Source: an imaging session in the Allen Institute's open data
# A drinking neuron in charge of the spout: motor cortex before and after a mouse loses its eagerness

One neuron in a mouse's motor cortex was given control of a water spout. When the cell was active, the spout moved toward the mouth. The spout came faster as the session went on, which looks like learning. Yet this neuron was as active during drinking, when it had nothing left to move, as in its final push, and most of the lasting gain in speed came from a slow rise in its resting brightness.

The larger changes were in the cells around it. For about ten minutes the mouse licked eagerly ahead of the arriving spout, and a second neuron parted from the cell it had fired with at rest and began to fire with the controlling one. Sixteen minutes in, within a few trials, the eagerness ended. The old pairing returned, that neuron's anticipatory activity fell by about half or more, and the cell most tied to licking responded half again as strongly while the mouse licked less. The speed of the spout showed none of this.

## The circuit and the task

Layer 2/3 of motor cortex is a network of interconnected excitatory cells that combines sensory and other cortical input and passes it to the output neurons below. A brain-computer interface lets the experimenter decide which of these cells matters. In published work with this task, mice raised the activity of the chosen cell, called the conditioned neuron, within tens of trials, while most other cells changed little (Daie and colleagues, 2026, bioRxiv preprint).

Here the mouse was a head-fixed female, nearly ten months old, whose excitatory neurons carried the calcium indicator jGCaMP8s. Nineteen hand-picked cells were followed about 125 µm deep in primary motor cortex, through four minutes of rest and 27 minutes of task. Activity is given as ΔF/F, the percentage by which fluorescence exceeds a cell's own slowly changing resting level. Each signal includes some light from surrounding fibres.

Each trial began with the spout withdrawing and a tone sounding. Fluorescence of the conditioned neuron above a fixed threshold, about its median at rest, stepped the spout forward with a delay of roughly half a second. Eleven steps, or 6 mm, had to be made within ten seconds, and a lick then released water. After a reward, the next trial waited until the neuron had quietened.

Of 127 trials, 113 were rewarded and ten timed out. On four the spout arrived and the mouse never licked it. I divide the session into an early phase (trials 1–30), an eager phase (31–85) and a late phase (86–127). The first boundary is a convenience, and the second marks a real break in behaviour. Besides the conditioned neuron, three cells stand out. I name them for when they were active: the lick cell, the approach cell and the withdrawal cell.

## What the cells do in a trial

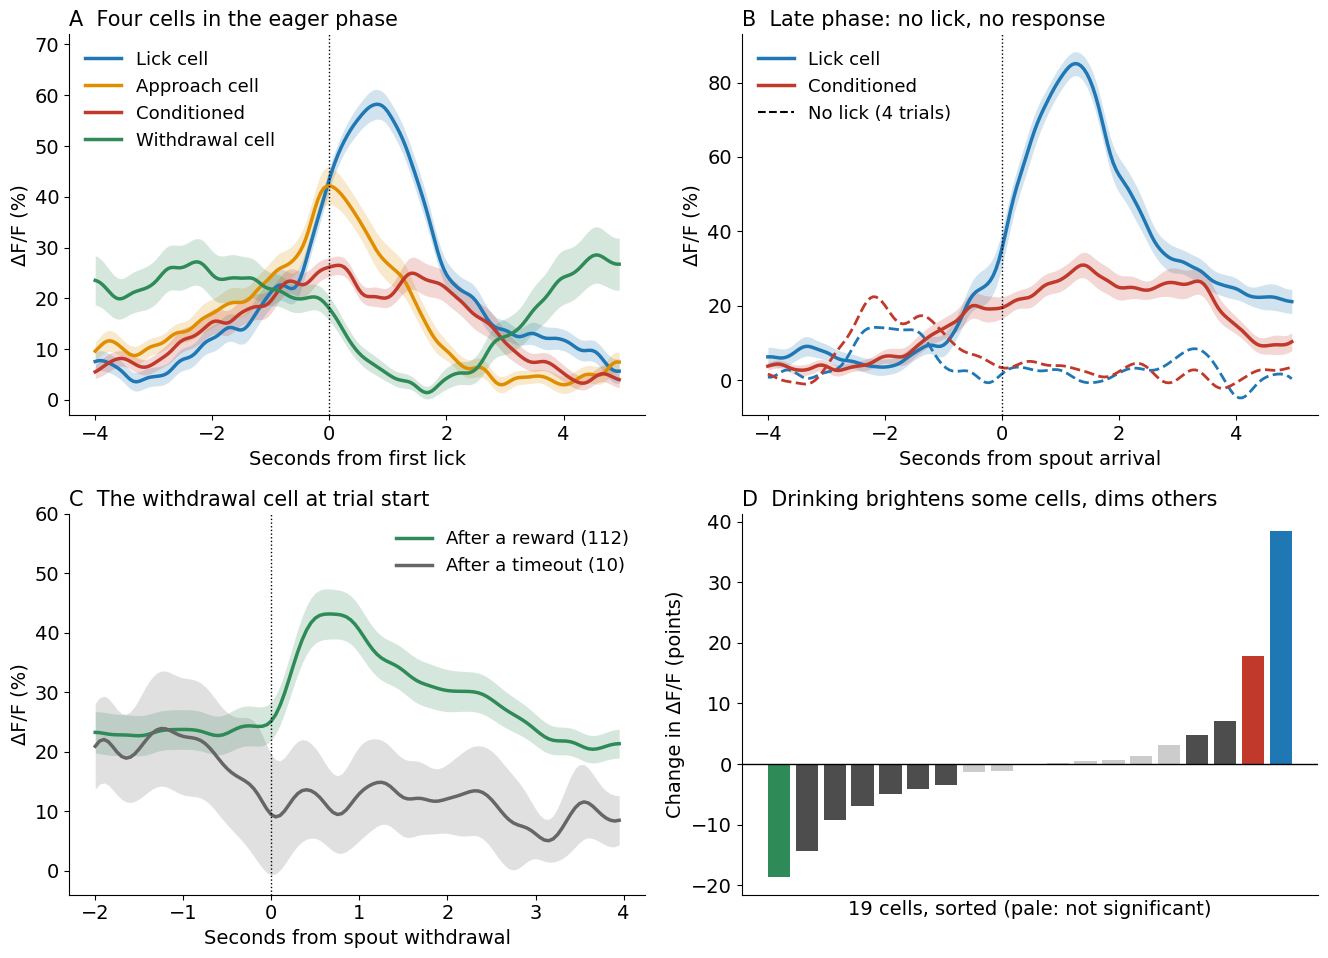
*Average activity around the first lick (A), the spout's arrival (B) and its withdrawal at the start of a trial (C), with standard errors. D compares drinking with the period 2–4 s before water.*

### 1. The conditioned neuron belongs to a drinking ensemble

The conditioned neuron averaged 10% ΔF/F while it was driving the spout, climbing to 26% in the last second before water. It then stayed at 24% for three more seconds, and its highest peak came after the water on 63 of 113 rewarded trials. The drinking response was already 26% over the first ten rewards, so this session did not create it, although earlier training might have.

Its closest companion was the lick cell, which responded on all 113 rewards. The two rose and fell together even at rest, before the task began, in a handful of shared bursts. Their correlation then was 0.71, the highest of all 171 pairs; the median pair gave 0.16, and shifting the two traces in time never gave more than 0.3. They are very unlikely to be one cell seen twice, because their frame-to-frame noise was independent and their responses had different shapes.

The four ignored arrivals separate the spout from the act of drinking. When the mouse licked in the late phase, the conditioned neuron reached 27% and the lick cell 75% shortly after arrival. When it did not lick, they stayed at 3% and 1%. A spout at the mouth was therefore not enough to drive either cell.

Both cells probably share an input related to mouth movement, or to the posture that goes with it. That membership had a cost under the rules of the task. The more the conditioned neuron's activity lingered after water, the longer the mouse waited for its next trial (rank correlation 0.71 before the late phase).

### 2. Activity builds in sequence before the tongue arrives

Seven of the 19 cells were reliably more active in the last second before the first lick. In the eager phase the conditioned neuron was halfway to its peak 1.6 s before the tongue touched, the approach cell 0.9 s before, and the lick cell 0.3 s before. The conditioned neuron's lead is imprecise and partly guaranteed, since its activity is what brings the spout. The order of the other two is not imposed by the task, and it held in the late phase too. In the early phase all three rose together, about 1.1 s before contact.

In the eager phase the approach cell climbed from 12% to 43%, peaked at the moment of first contact and fell away as drinking began. The lick cell peaked 0.8 s later, at 60%. The approach cell's climb belonged to the coming lick more than to the spout's position. More than a second before any lick, it was no more active with the spout near (10%) than far (13%).

This looks like a handover from getting ready to drinking. The mouse can probably feel or hear the spout coming, and the approach cell may take part in preparing to meet it. It could equally be following a paw, the jaw or licks that fell short, since only contacts with the spout were registered and no video was available.

Activity before the trial began told little. None of the 19 cells predicted how quickly the spout would then arrive (no rank correlation exceeded 0.19 in size). Daie and colleagues did find such a prediction in populations of hundreds of cells, and a sample this small could easily miss it.

### 3. One cell often answers the loss of the spout

Eight cells brightened as a trial began, and the withdrawal cell did so most. After a rewarded trial it jumped by 18 percentage points on average, and by more than 10 points on 46% of such starts. After the ten timeouts its activity was already falling before the spout moved, and the withdrawal changed it by only −2 points on average (p = 0.02 for the difference). The tone was the same in both cases, which argues against a simple response to sound.

One difference was that after a reward the spout left from right beside the mouth, whereas after a timeout it had only come part of the way. The cell also responded strongly after two of the four ignored arrivals, when the spout left from beside the mouth without having given water. It may signal the touch of the departing spout, but only 19 of its 81 large calcium events began at a trial's start. It more probably follows a movement that the departing spout often provokes and that the mouse also makes at other times.

### 4. Drinking excites some cells and dims others

Between 0.7 and 2.2 s after water, four cells were brighter than they had been a few seconds before it and seven were dimmer, by 3 to 19 points. All eleven changes exceeded those found at shifted times and held in both odd and even trials. Neither direction dominates: compared with the pause before the trial, about seven cells were brighter and five dimmer. The withdrawal cell dropped furthest, from 25% to 6%, as its large calcium events all but stopped.

A plausible mechanism is competition, in which the cells engaged by drinking recruit local inhibition that silences cells serving other actions. No inhibitory neurons were recorded, however, and the withdrawal cell could simply lose its input while the mouse drinks.

The smaller dips need more caution. The brain shifted about 2 µm during licking, and changes in blood volume can alter two-photon fluorescence by amounts comparable to real responses (Yogesh and colleagues, 2025, eLife). Such effects are unlikely to erase the withdrawal cell's large events, which filled 20% of the time before water and 3% during drinking. But the next two most strongly dimmed cells kept their troughs near 2 s after water even when lick bouts later halved in length, so their dips could be optical.

## What changed over the session

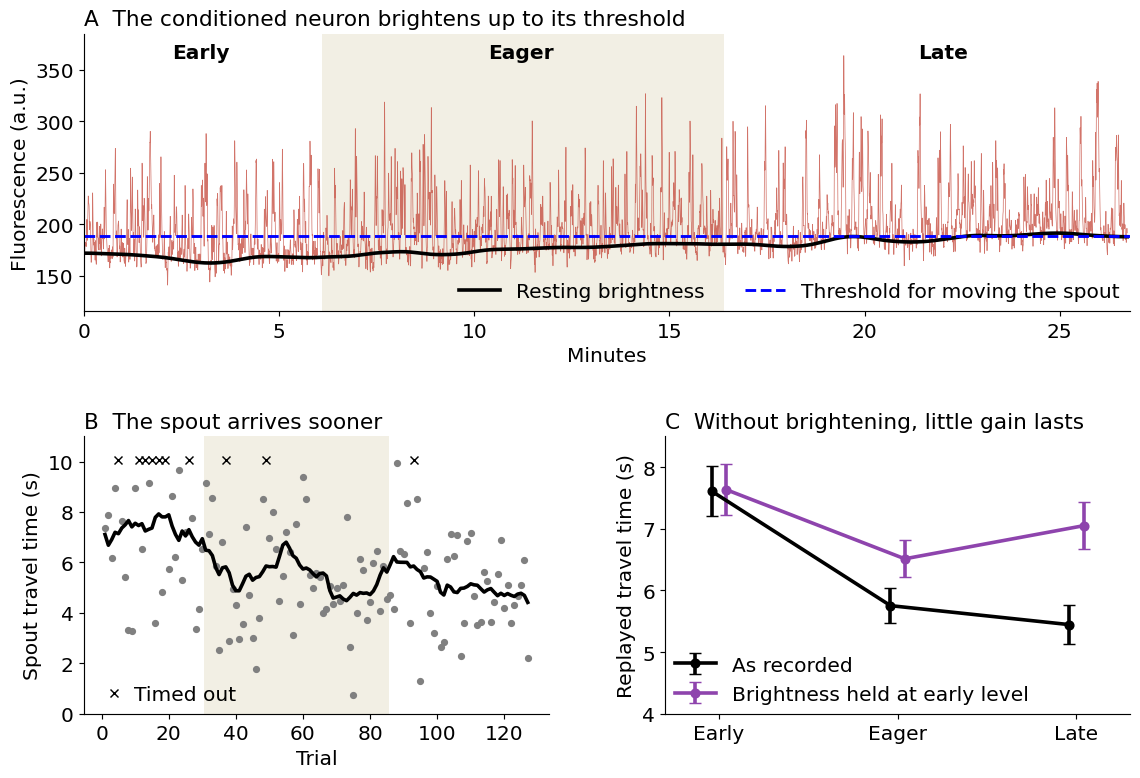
*The conditioned neuron against its fixed threshold (A), the spout's travel time with a running average (B), and travel times obtained by replaying the neuron's signal through the rule that moves the spout (C, with standard errors).*

### 5. The conditioned neuron gained little that lasted

The spout's mean travel time fell from 7.3 s in the early phase to 5.5 s in the eager phase and 5.2 s in the late phase, counting timeouts as ten seconds. Timeouts fell from 7 of 30 trials to 2 of 55 and then 1 of 42.

The neuron's activity did not follow that curve. While driving the spout it averaged 9.5%, 12.0% and 6.8% in the three phases. The rise was within trial-to-trial scatter (p = 0.19). The fall partly reflects the task, since a brighter cell completes the journey with less activity. Over a fixed first three seconds of each trial the neuron averaged 8%, 12% and 9%, ending where it began.

Its resting brightness, meanwhile, rose by 11%. It began the task below its level at rest, recovered, and ended almost exactly on the threshold, where noise alone could step the spout forward. In the late phase, 25 of 41 arrivals happened without the neuron ever exceeding 20% ΔF/F. Before then only 8 of 76 had.

The recorded signal, replayed through the rule that moves the spout, reproduces the real travel times closely (correlation 0.96). With resting brightness held at its early level, the replayed early-to-late gain of 2.2 s shrinks to 0.6 s, which is indistinguishable from zero (95% interval −0.5 to 1.7 s). Even the neuron's activity from the rest period, lifted to the late brightness, would have delivered the spout in time on every attempt. At the dim early level it would have succeeded half the time or less, against the real 77%, so the task seems to have engaged the neuron from the start.

There is a hint of improved control in the eager phase, when 1.1 s of a 1.9 s gain survived with brightness held fixed. That remainder is borderline, because other reasonable ways of removing the brightening leave it indistinguishable from zero. If the neuron was put to better use, it was for only about ten minutes.

The brightening was probably optical, perhaps a slow drift through the focal plane, for the tissue also slid about 4 µm sideways. The median neighbour brightened by only 2%, but one nearly silent cell brightened by 15%. A slow rise in steady firing cannot be excluded.

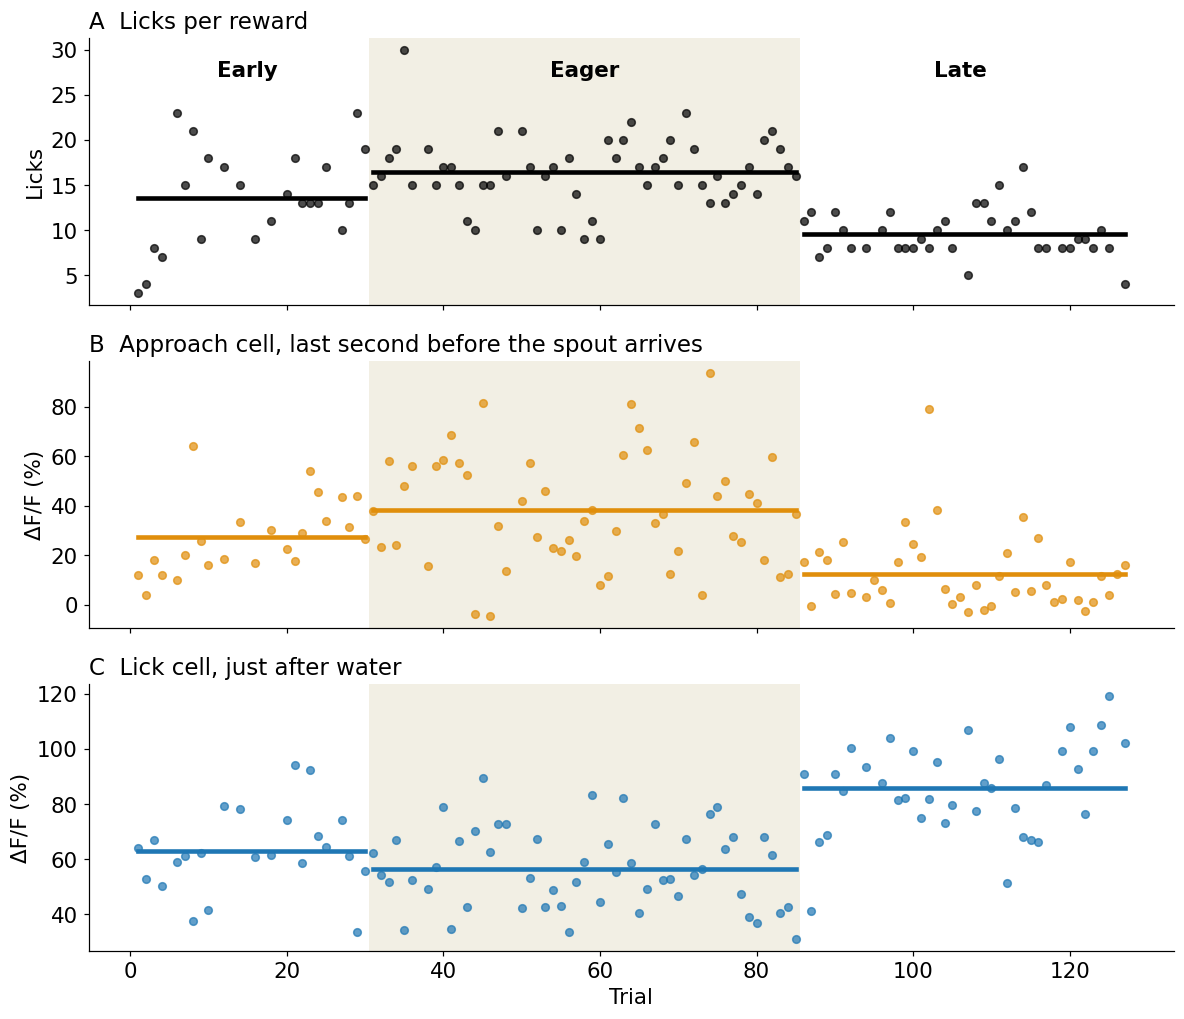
*Each dot is one trial, and horizontal lines are phase means. Licking and the approach cell fall at about the same point at which the lick cell steps up.*

### 6. When eagerness ends, anticipation falls and the lick cell grows

What the mouse clearly acquired was anticipation. It touched the spout before the final step on 8 of 23 rewarded trials in the early phase and on 47 of 53 in the eager phase, typically by a quarter of a second. Then, after 76 rewards, this dropped to 8 of 37. The median drinking bout shrank from 16 licks to 9, and the delay from arrival to the rewarded lick grew from 0.11 to 0.39 s. All four ignored arrivals came after this point. The licking rhythm stayed near 7 per second.

The change was abrupt. From the eager phase onward, a single step at trial 86 explains 55% of the variation in bout length, against 41% for a steady decline. The approach cell and the lick cell, each considered without reference to behaviour, place their own steps at trials 83 and 90.

They stepped in opposite directions. In the last second before arrival the approach cell fell from 38% to 13%. Part of that fall reflects later licking, but in the second before the first lick it still dropped from 32% to 17%. The lick cell's response just after water rose from 57% to 86%. Both cells' changes are far beyond trial-to-trial scatter. The lick cell was not counting licks, since the first second after water held about eight in both phases. Nor can a general change in brightness raise one response while lowering another.

Activity also lingered after drinking. Two to four seconds after water, the conditioned neuron rose from 9% to 21%, and one other cell from 5% to 15%. The conditioned neuron's lingering, together with its brighter resting level, stretched the median wait for the next trial from 5.7 to 8.8 s. Rewards fell from 5.1 to 3.6 per minute although the spout travelled as fast as ever.

Satiety is the most likely trigger. My guess is that a thirsty mouse prepares while the spout approaches, so that drive to these cells is spread over seconds, whereas a sated mouse waits and then starts from cold, with a larger and later burst. A different way of drinking is a serious alternative. The brain's displacement after water lasted as long as before, so the mouth may have kept moving after the tongue stopped touching the spout.

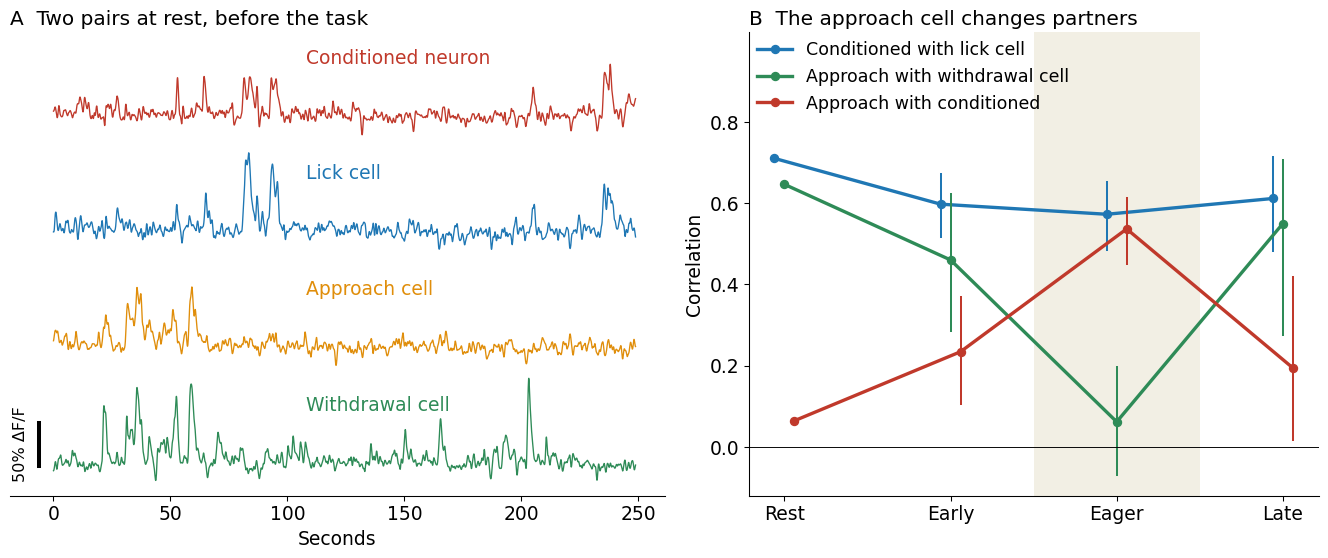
*At rest the four cells form two separate pairs (A). B shows their correlations at rest and while the spout was travelling, with 95% intervals for the task phases.*

### 7. The approach cell changes partners, then changes back

At rest, the approach cell fired with the withdrawal cell (correlation 0.65, the second-strongest pair, mostly from one spell of activity) and was unrelated to the conditioned neuron (0.06). During the task this arrangement turned over. While the spout was travelling, its correlation with the withdrawal cell was 0.46 in the early phase, 0.06 in the eager phase and 0.55 in the late phase. Its correlation with the conditioned neuron did the reverse: 0.23, 0.54 and 0.19.

The bond between the conditioned neuron and the lick cell hardly moved, at 0.60, 0.57 and 0.61, so correlations were not simply shifting everywhere. The withdrawal cell also remained active throughout the eager phase, which means the approach cell had not just lost its partner to silence.

The swap persisted after allowing for measured brain movement and for the background signal shared by quiet cells. It was also present more than 1.5 s before any lick. The break with the withdrawal cell was the largest change among all 171 pairs and stands after allowing for that many comparisons (p about 0.001, although the phases were drawn after seeing the data). The new link to the conditioned neuron is borderline by the same standard (p = 0.06). Much of it comes from both cells climbing as the spout arrives, and without that shared average climb it falls from 0.54 to 0.30.

A pairing that dissolves and returns within minutes, in step with behaviour, is more easily explained by changing input than by rewiring. The approach cell probably receives at least two drives, one shared with the withdrawal cell and one with the drinking ensemble, and the animal's state or movements set which dominates. This does not contradict the changes in connectivity that Daie and colleagues measured between sessions. It does show that a neuron can come to fire with the conditioned neuron during apparent learning without the bond being a lasting one.

## What this session suggests

In this one mouse, the conditioned neuron kept the partner it already had at rest. The simplest reading is that the mouse moved the spout by getting ready to drink. Readiness would excite the drinking ensemble, the ensemble would pull the spout closer, and the closer spout would increase readiness. Such a loop needs no new selectivity for the conditioned neuron, and it should weaken when thirst does. That loop is a hypothesis, since nothing here was perturbed and neither thirst nor body movement was measured.

The measured result is narrower. Among 19 selected cells, the size of anticipatory activity, the size of a drinking response and the pairing between cells all changed within a few minutes, together with the way the mouse licked. A brighter resting signal kept the spout arriving on time throughout.

